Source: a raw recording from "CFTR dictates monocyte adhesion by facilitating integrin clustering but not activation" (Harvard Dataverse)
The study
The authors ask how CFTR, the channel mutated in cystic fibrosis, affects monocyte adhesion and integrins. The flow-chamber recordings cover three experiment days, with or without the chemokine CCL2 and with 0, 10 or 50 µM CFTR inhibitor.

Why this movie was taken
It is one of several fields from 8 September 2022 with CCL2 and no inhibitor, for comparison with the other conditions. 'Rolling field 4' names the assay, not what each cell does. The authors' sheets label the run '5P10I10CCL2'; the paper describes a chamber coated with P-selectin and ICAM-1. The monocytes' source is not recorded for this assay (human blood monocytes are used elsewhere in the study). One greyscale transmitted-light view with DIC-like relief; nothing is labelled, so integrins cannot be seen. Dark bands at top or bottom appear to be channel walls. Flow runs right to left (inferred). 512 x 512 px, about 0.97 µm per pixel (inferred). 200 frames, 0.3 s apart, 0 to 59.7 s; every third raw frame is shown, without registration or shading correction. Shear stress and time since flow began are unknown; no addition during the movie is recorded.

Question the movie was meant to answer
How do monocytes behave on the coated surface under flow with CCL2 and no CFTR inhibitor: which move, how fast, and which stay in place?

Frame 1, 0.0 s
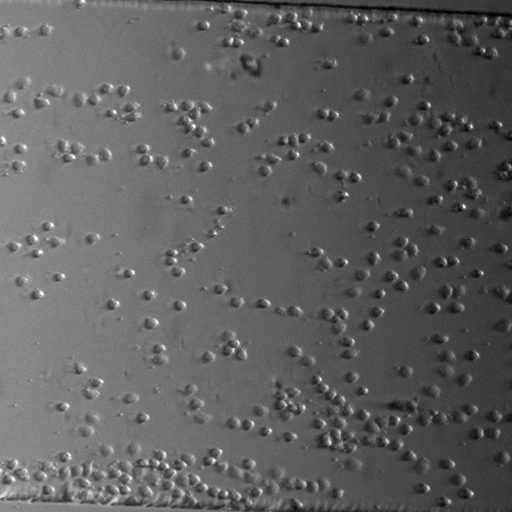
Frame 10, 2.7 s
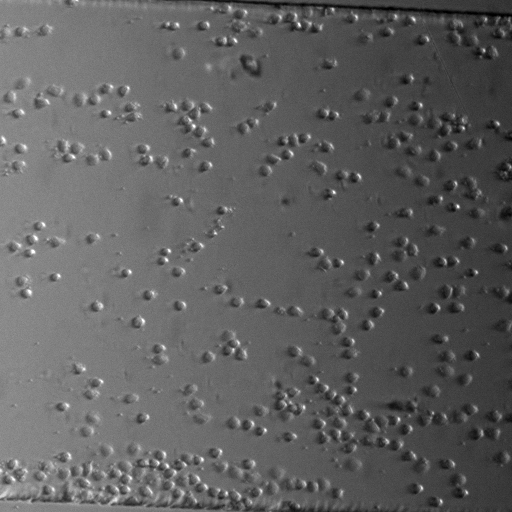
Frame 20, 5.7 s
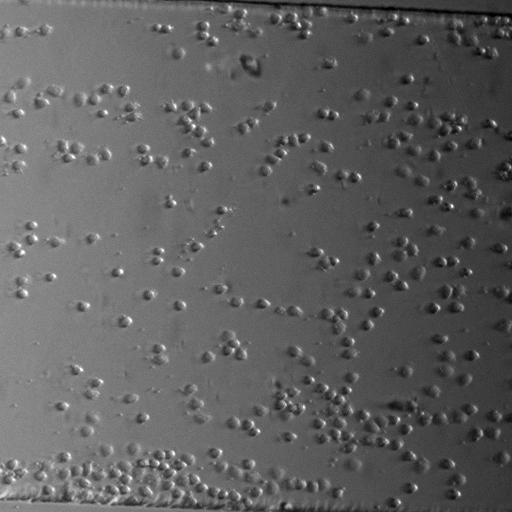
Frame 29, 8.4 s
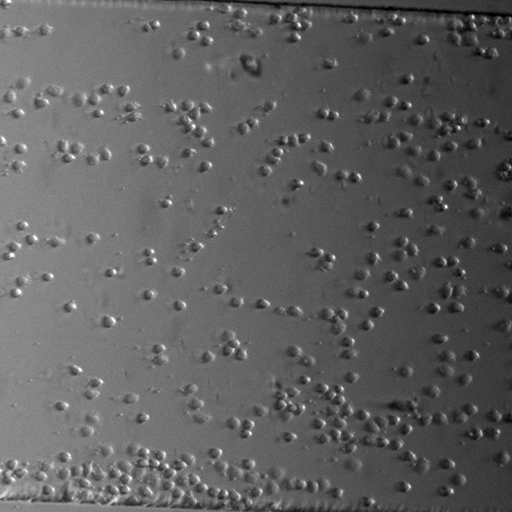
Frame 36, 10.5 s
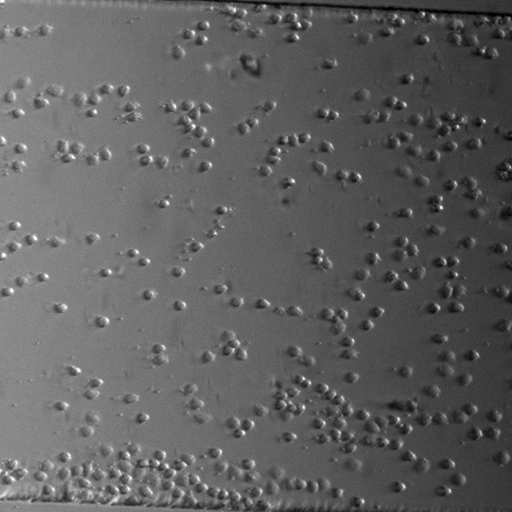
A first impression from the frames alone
A rolling pair parts, rejoins and swaps lead for a minute without separating. Seen by eye in the close-ups: two small monocytes start side by side and travel about 140 µm (about 2.3 µm/s) in parallel lanes about 9 µm apart. One pulls about 15 µm ahead along the flow by 13.2 s, the other catches up by about 22 s, a gap of about 9 µm opens around 41 s, the lead passes to the other cell near 48 s, and they are level at 59.7 s. Isolated rollers here range from 1 to 6 µm/s, so independent cells should drift apart. Notes 4, 10 and 11 describe short pieces of this, partly as weak contact, but not the full return. Inference: a stretchable membrane or homotypic selectin tether, shelter from flow by the leading cell, or a shared adhesive strip could couple them. At the widest gap the centres are farther apart than one cell diameter, so body contact alone may not explain the return.

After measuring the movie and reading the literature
Two rolling cells drift apart, then meet again
Two blood cells rolling side by side drift about 15 µm apart and come level again within a minute, and in this one pair nothing measured requires a link between them, because independent cells with similar average speed often do the same.

Monocytes rolling on P-selectin move in fits and starts. The first reader saw two small rollers travel in parallel lanes, part, rejoin, exchange the lead and end level, and proposed a coupling. I cannot test its molecular cause: nothing is labelled, no blocking was done, and the raw 0.1 s frames were unavailable.

The movement is real in this one pair. The cells travelled 141.3 and 141.0 µm in 59.7 s. Spacing along the flow rose from zero to about 14 µm at 13-18 s, fell to 3 µm at 22.5 s, stayed at 5-8 µm for much of the time to 42 s, reversed near 48 s and ended at 0.1 µm. Close-ups show lanes and identities kept, although one track has a short interpolated gap in contact. The stage does not drift, and taking every third frame cannot create changes lasting seconds.

A link across the gap is not supported. The pair's speed fluctuations are uncorrelated at 0.9, 1.5 and 3 s, and its tendency to return is no stronger than in independently scrambled copies (p = 0.28). Parting and return are separate bursts, one by each cell. Such bursts are ordinary in rolling leukocytes, and tether breaks can cause them.

Chance is sufficient once mean speeds are similar. Scrambled copies stay within the observed spacing in 28-47% of runs, and 32% of speed-matched remote pairs (n = 104) do so. Against this, only 5-8% of scrambled runs also end within 2 µm, and only 6-9% of unmatched remote pairs stay as close. The pair was chosen because it stayed together, which makes such figures hard to weigh. Touching pairs in the six movies were not more persistent than remote ones: 12 of 29 against 46% over 15 s. Other starting rules give 9 of 29 and 5 of 17.

One measurement points the other way. In 11 pairs with at least 9 s of contact, speed changes are weakly shared: median correlation 0.24, positive in 8. After correction for choosing pairs that stay close, p is 0.03 or 0.08, depending on the statistic; for the described pair alone it is 0.30. Friction, adhesion or sheltering in contact therefore remains possible. It would not account for the return from 17 µm, and the restoring test would miss a weak spring. No strand is visible, but the averaged image is spoiled by debris.

The source paper could not be opened; its record mentions no paired rolling. I conclude that chance companionship of two jerky rollers is the most likely reading, at about 75%.

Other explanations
Contact adhesion, friction or flow sheltering while touching: about 17%. For: the 11-pair excess above, and long contact of this pair at 22-50 s. Against: this pair alone is not significant (p = 0.30), and it would not explain the return from 17 µm, when the cells were apart (inference).
Membrane tether or homotypic selectin bridge across the gap: about 4%. No strand is seen at 9-20 s. A co-moving average of frames 37-63 shows no clear straight strand, but stationary debris smears through it, so this is not a clean test. The sensitivity to a thin strand was not calibrated.
Shared adhesive strip as the main cause: about 3%. A third roller 20 µm to the side moved at 1.91 µm/s, uncorrelated with A (-0.08) and B (0.14). A strip could give similar mean speed without coupling.
Tracking error or exchange of identity: below 1%. Stage drift: excluded.
Projection or excerpting: a single transmitted-light view hides height, so contact is inferred from centre distance. Keeping every third frame could hide very short jumps but cannot create the parting and return, which last seconds. There is no averaging in the tracked frames.

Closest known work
Nearest opened: PMC1839892 (chosen passages), simulated leukocyte rolling compared with published experiments; rolling is jerky stop-and-go with highly fluctuating velocity and cells differ. Same: the fluctuations that explain the wandering spacing. Differs: single cells, no pair spacing. What is left as new is only the description of one pair and a weak statistical hint for long contacts.
PMC4928115 (chosen passages): breaking of a load-bearing tether gives a forward microjump in neutrophils on P-selectin; tethers about 1-30 µm. Same: a possible cause of A's burst. Differs: tethers to the substrate, mouse neutrophils, 6-10 dyn/cm2.
PMC3281875 (chosen passages): flow and drag around an adherent leukocyte and a tumour cell; drag falls when bodies touch. Same: sheltering between near cells. Differs: one is stationary and cell types differ.
PMC13685610 (chosen passages): follow-up of the same subject; nothing on pairs in the passages read.
PMC8230032 (neutrophil tether review): not opened, abstract only.
Work on interaction between stably rolling cells exists as I recall, but searches did not return it; a lead, not a test.

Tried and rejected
A single-template tracker locked on to a stationary cell and was discarded. A first co-moving average failed for a coding reason; the repeat was spoiled by stationary debris.
An uncorrected comparison of long-contact pairs gave p = 0.007 (weighted), 0.039 (median) and 0.11 (sign test). It was replaced by the virtual-contact null, because choosing pairs that stay close favours shared speed changes; this gave 0.03 and 0.08. Pooled over 45 touching pairs and 203 bins the correlation is 0.09, 95% interval -0.01 to 0.19.
Earlier tests showed no excess: 15 s divergence 15.2 µm for 55 near pairs against 14.2 µm for remote pairs, p = 0.14. The second main-movie pair had a maximum of 19.9 µm, equal to the null median, p = 0.50; its speed correlations were 0.14, 0.07 and 0.26.
Tracks in crowded fields are fragmented, so pair counts there are incomplete.

